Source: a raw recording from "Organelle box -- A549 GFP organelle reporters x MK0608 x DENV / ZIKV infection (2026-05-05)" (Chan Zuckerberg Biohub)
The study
Live A549 human lung adenocarcinoma cells carry one GFP organelle marker and one mCherry virus reporter. Wells combine MK-0608, an inhibitor of viral genome replication, or its solvent DMSO with no infection, dengue or Zika virus. The collection compares these conditions in 3D every 6 h.

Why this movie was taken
It is one field of well G3, uninfected with 30 µM MK-0608, a drug-without-virus control to set beside uninfected DMSO (G2) and Zika with DMSO (G4). Top left: GFP-G3BP1, a stress granule marker (maximum projection that may not span the whole cell depth). Top right: label-free phase, one plane. Bottom left: mCherry pAL17, a ZIKV translocation sensor; from general knowledge, such sensors are anchored in the endoplasmic reticulum and move into the nucleus once cut by the viral protease. Bottom right: merge, GFP green, mCherry magenta. Four frames at 0, 6, 12 and 18 h after the first; 0.353 µm per pixel. Fluorescence is shown at gamma 0.7 with fixed contrast, and bright parts can saturate. Bleaching, drift and focus are uncorrected. Cells can move, divide or detach unseen between frames; fields of one well may overlap.

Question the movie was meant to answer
In uninfected cells given MK-0608, how are G3BP1 and the sensor distributed, and do they or the cells change over 18 h?

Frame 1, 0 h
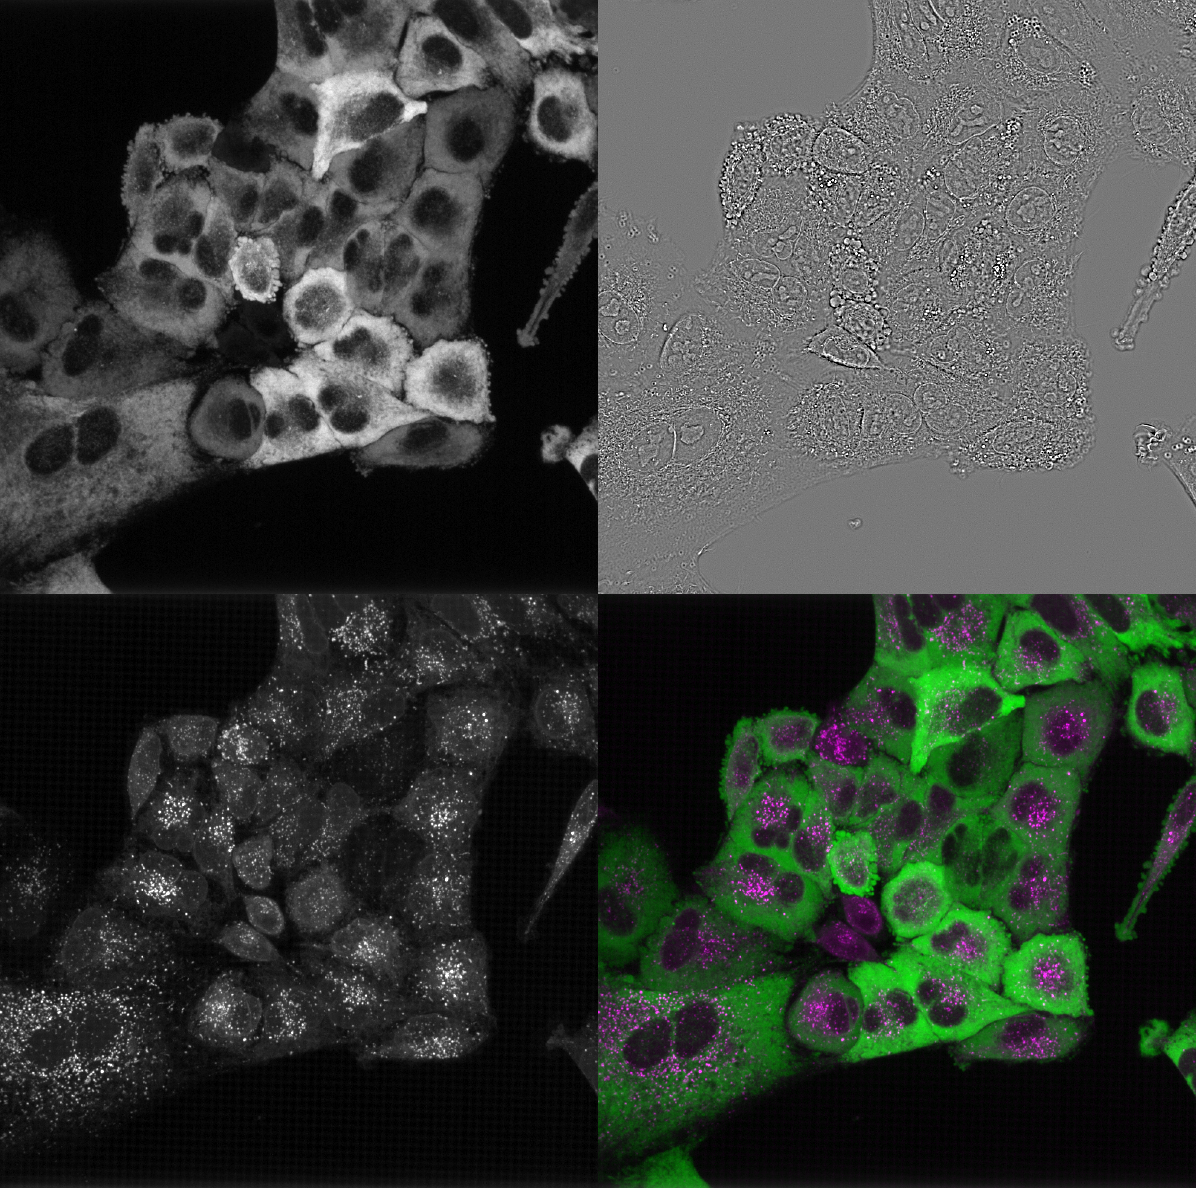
This uninfected A549 lung epithelial island is a baseline for a drug whose main target is absent. MK-0608 is an adenosine analogue known to block flavivirus RNA polymerase, so any change here would point to host effects of the drug or to culture itself. G3BP1 is an RNA-binding protein that normally stays dispersed in the cytosol. When translation initiation stalls, it condenses with untranslated mRNA into stress granules.

At this point most cells show no sign of that stress: G3BP1 fills the cytoplasm smoothly and is largely excluded from nuclei. A few rounded, bright cells carry small specks, too sparse to call stress granules. G3BP1 level varies widely, and a few cells have almost none, probably from uneven transgene expression.

With no viral protease to cut it, the sensor should not accumulate in nuclei. It gathers in puncta, often beside the nucleus, and no nucleus stands out as strongly filled, although many carry a faint haze close to that of nearby cytoplasm. The sensor is more punctate than a plain ER network; the spots may be lysosomes holding acid-resistant mCherry, or aggregates. In rounded cells, cytoplasm above and below the nucleus could add to the haze.

The cells are mostly spread and in contact, with intact nuclei and nucleoli in phase. Several have paired or lobed nuclei, including one giant binucleate cell, suggesting earlier failed divisions.

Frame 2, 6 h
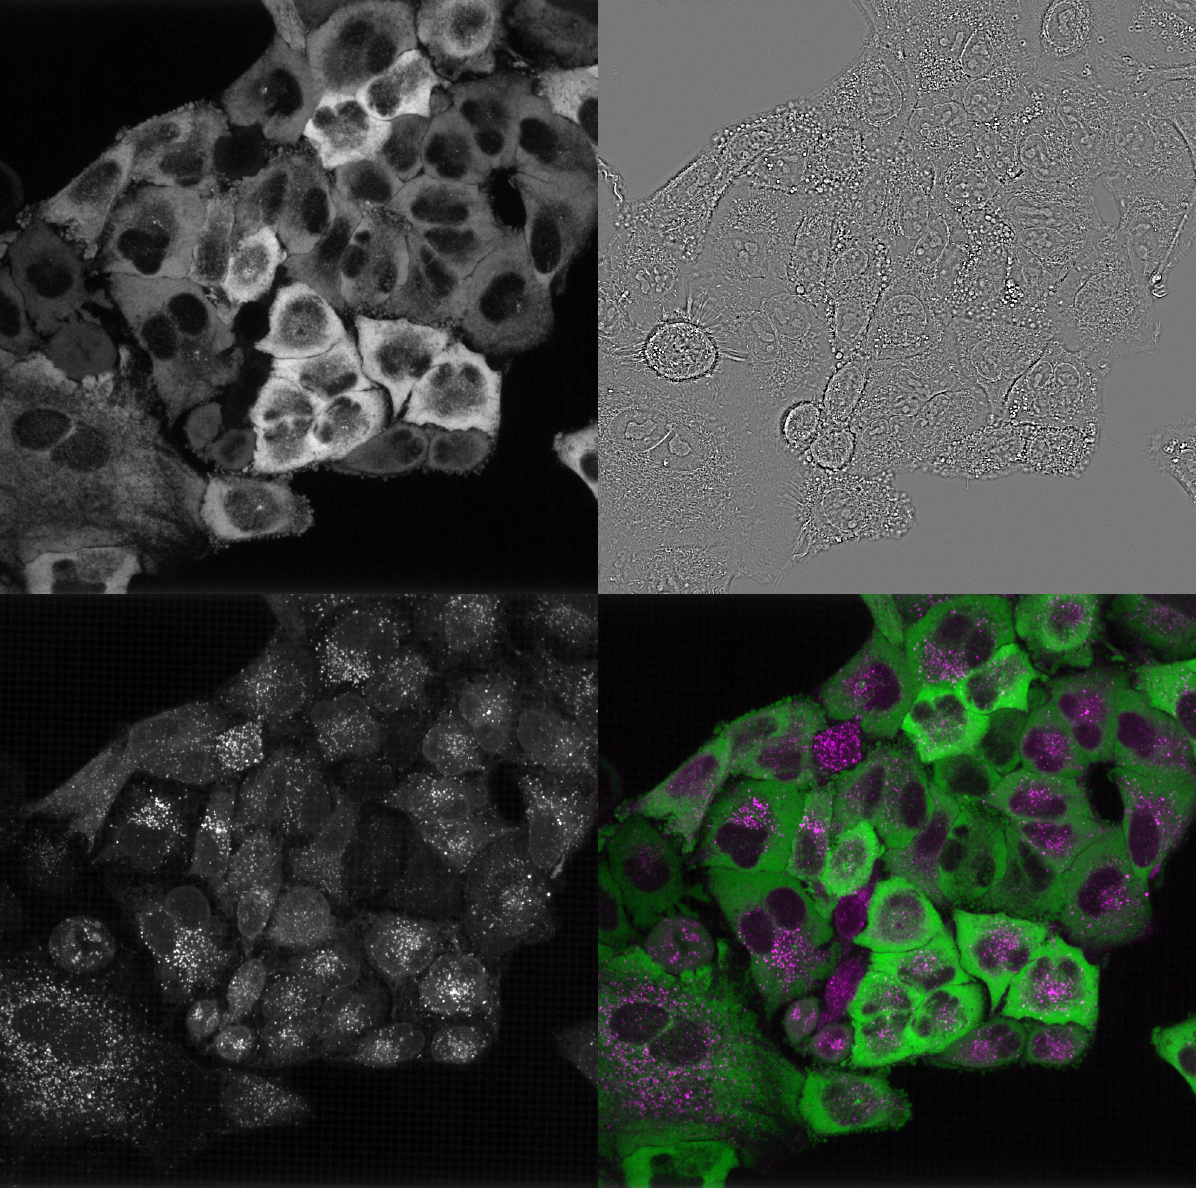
The uninfected cells keep dividing and spreading under MK-0608. The clearest case is a very G3BP1-rich cell near the upper edge: it was single at 0 h and is now two similarly bright neighbours with lobed or indented nuclei, so it probably divided within these six hours. A cell on the island's flank has likewise given way to two neighbours with flat nuclei facing each other, as fresh sisters often have. Beside the giant cell, another has rounded up on radial retraction fibres, and G3BP1 fills it without a dark nucleus. That fits mitosis after nuclear envelope breakdown, when cytosolic proteins can enter the former nuclear space. Two small round neighbours at the lower margin are probably new daughters of the rounded cell there at 0 h; a flat cell at the same edge has likely become a pair too. Six-hour gaps hide the divisions themselves. The giant cell keeps its two nuclei.

Several bright, rounded cells have flattened into polygons and closed gaps with neighbours, so their earlier shape was not a sign of dying. G3BP1 stays diffuse, with no clear stress granules, arguing against a strong translation block. The sensor remains in perinuclear puncta and fills no nucleus strongly, as expected without viral protease. The G3BP1-poor cells persist, supporting uneven expression.

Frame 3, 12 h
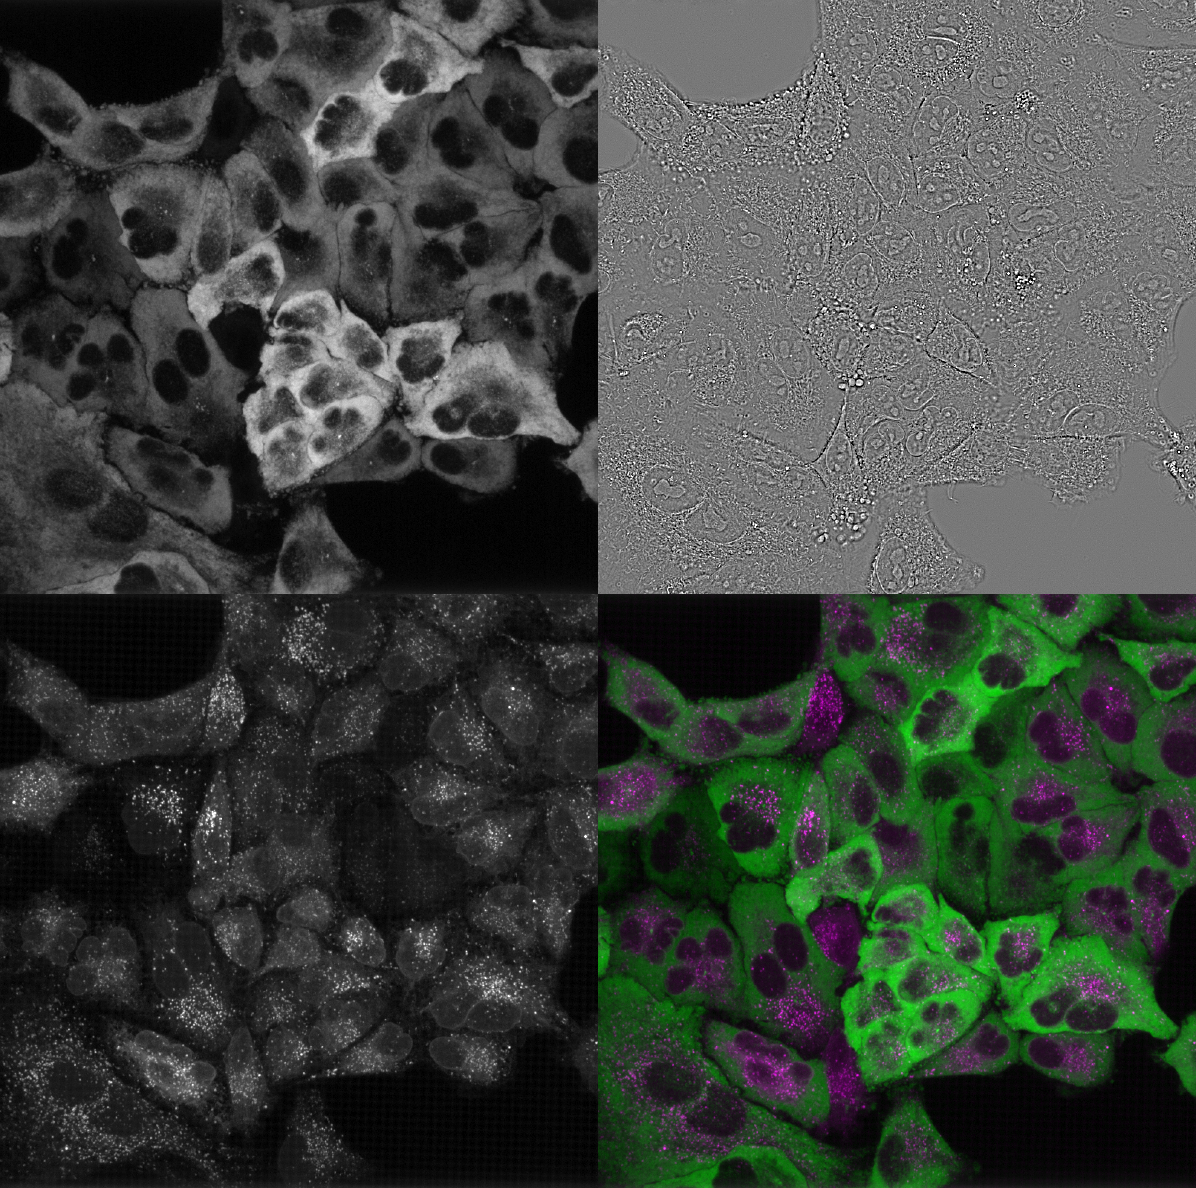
The island keeps proliferating under MK-0608, though some divisions look faulty. The mitotic cell beside the giant cell has exited mitosis. In its place lie two flat neighbours, one with three separate nuclei and one with an irregular nucleus. They are probably its daughters, whose nuclear envelopes re-formed around poorly gathered chromosomes. On the island's opposite flank, a spread cell with one kidney-shaped nucleus has likewise given way to two neighbours with deeply lobed nuclei, perhaps another such division. Where the two small round daughters sat at 6 h, I now see one flattened, multilobed cell; they may have re-fused after incomplete cytokinesis, although one could have moved away. The tightly packed G3BP1-rich group has gone from about four cells to seven smaller ones, beside two larger bright neighbours, so divisions probably occurred there unseen.

Cells have also spread into gaps. With lobed nuclei present from the start, these defects cannot be blamed on the drug from this field alone.

G3BP1 remains diffuse, with only sparse specks. The sensor stays in perinuclear puncta, while faint rims around some nuclei fit an uncut pool in the nuclear envelope and ER.

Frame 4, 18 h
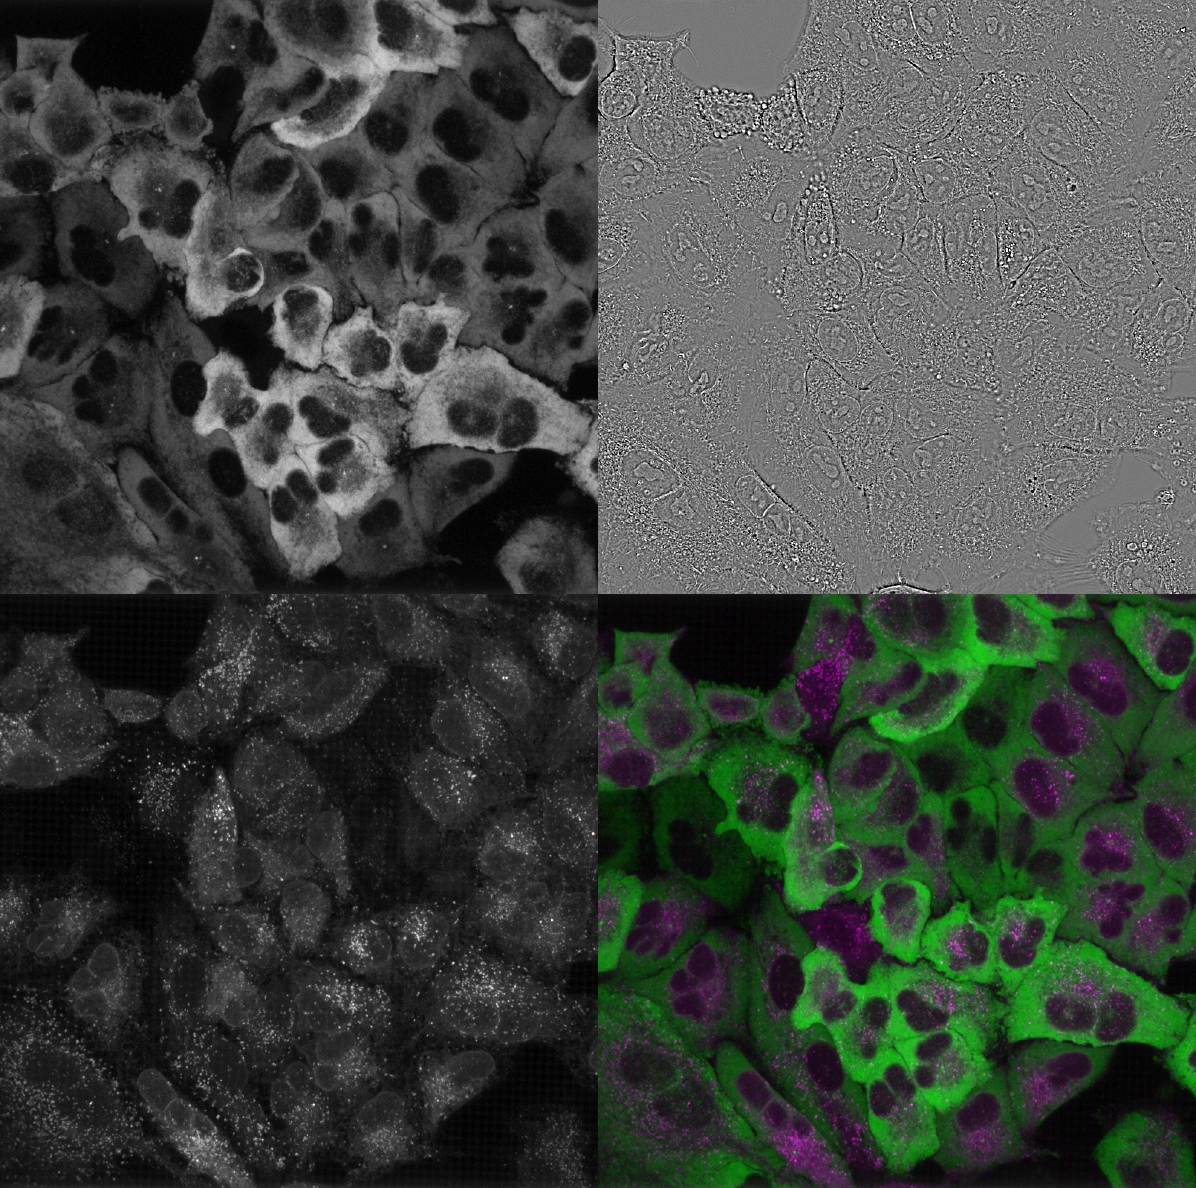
The island is now mostly spreading and rearranging. The G3BP1-rich cells have flattened and loosened from one another, with lamellar edges and sharper dark nuclei, and their number looks unchanged. Thinner cells put less G3BP1 above and below each nucleus, so this is probably a shape change rather than nuclear export. Cells below them have advanced into the open space. At the upper edge, two small, granular cells with one nucleus each lie where a bridge already holding two nuclei spanned the gap at 12 h. A new mitosis is not needed to explain them: overlapping cells, or a binucleate one, probably pulled apart and contracted.

The three-nucleus cell, its irregular neighbour and the giant binucleate cell persist, and the suspected re-fused cell has elongated with several nuclei. Multinucleation is therefore compatible with survival here.

After 18 h, G3BP1 still shows only sparse specks, so MK-0608 has provoked no visible stress granule response. The sensor remains in puncta, which have dimmed, and nuclear rims are clearer, fitting an uncut ER-linked pool. Flat nuclei with sharply excluded G3BP1 still carry a faint sensor haze about level with nearby cytoplasm. Overlying cytosol therefore explains it poorly; sensor on the nuclear envelope's faces, or a small pool inside, fits better.

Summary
A549 cells normally keep G3BP1 dispersed in the cytosol and condense it with untranslated mRNA into stress granules when translation initiation stalls. The ER-anchored sensor should accumulate in nuclei only after viral protease cuts it. With no virus, MK-0608 lacks its polymerase target, so this island tests host effects.

At 0 h G3BP1 was diffuse and mostly outside nuclei, and the sensor sat in largely perinuclear puncta. By 6 h compact cells had spread, a very G3BP1-rich cell and several others had probably become pairs, and one cell beside the giant binucleate cell had rounded up, probably in mitosis. By 12 h that rounded cell had been replaced by flat cells with several or irregular nuclei, a small round pair by one multilobed cell, and the tight G3BP1-rich group held more, smaller cells. By 18 h that group had flattened and loosened. Cell cover rose from about 60% to about 85% of the field over 18 h. Divisions and lineages are inferred across six-hour gaps.

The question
G3BP1 stays diffuse and cytoplasmic in all four frames. Compact specks stay sparse, about 20–40 per 10,000 µm² with no upward trend, as in two DMSO fields; in a Zika-infected DMSO field the same count rises from about 40 to over 200. The sensor stays mainly in puncta. Nuclei carry a faint haze near the level of their surroundings, as they do in DMSO, whereas in Zika infection they fill to about three times their surroundings. The brightest sensor signal falls by about 40%, while the median signal over cells holds steady; DMSO fields show a fall of about 30–35%, so the drug need not be involved. Cells spread, rearrange and probably divide, with no obvious widespread death, and DMSO fields fill in similarly. Within these few fields MK-0608 therefore has no distinguishable effect on either marker. Brief granules between frames, and subtler or rarer effects, remain untested; fields of one well are not independent replicates.

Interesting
1. Lobed and multiple nuclei are common from 0 h, and at least two probable divisions ended in abnormal nuclei by 12 h. DMSO fields also contain such nuclei from their first frame, so the drug is not required, though a change in their frequency was not counted. They could reflect chromosome missegregation or failed cytokinesis, from the line, reporters or imaging. I am confident of the nuclear shapes, less of their origin. Test: DNA-labelled imaging every few minutes, with and without drug, scoring division outcomes.

2. Bright sensor puncta might be lysosomes retaining mCherry after ER turnover, or aggregates. mCherry is known to stay fluorescent in lysosomes and can be released there from fusion proteins [PMC3931630]. The puncta dim while the median signal holds, which uniform bleaching or lamp decline would not readily give; dispersal, turnover or flatter cells could. The puncta are clear; their identity is a guess. Test: co-stain for LAMP1 and an ER marker, and block lysosomal degradation.

3. At 18 h a thin G3BP1-rich crescent curves around a round, dark body near the island's centre. It looks like engulfment, but the body has nucleoli in phase and a faint sensor rim, and the G3BP1-rich cell had a nucleus in about this place at 6 and 12 h. It is therefore probably that cell's own nucleus, pressed against its edge beside an overlapping neighbour. Confidence is moderate. Test: membrane- and DNA-labelled 3D stacks.

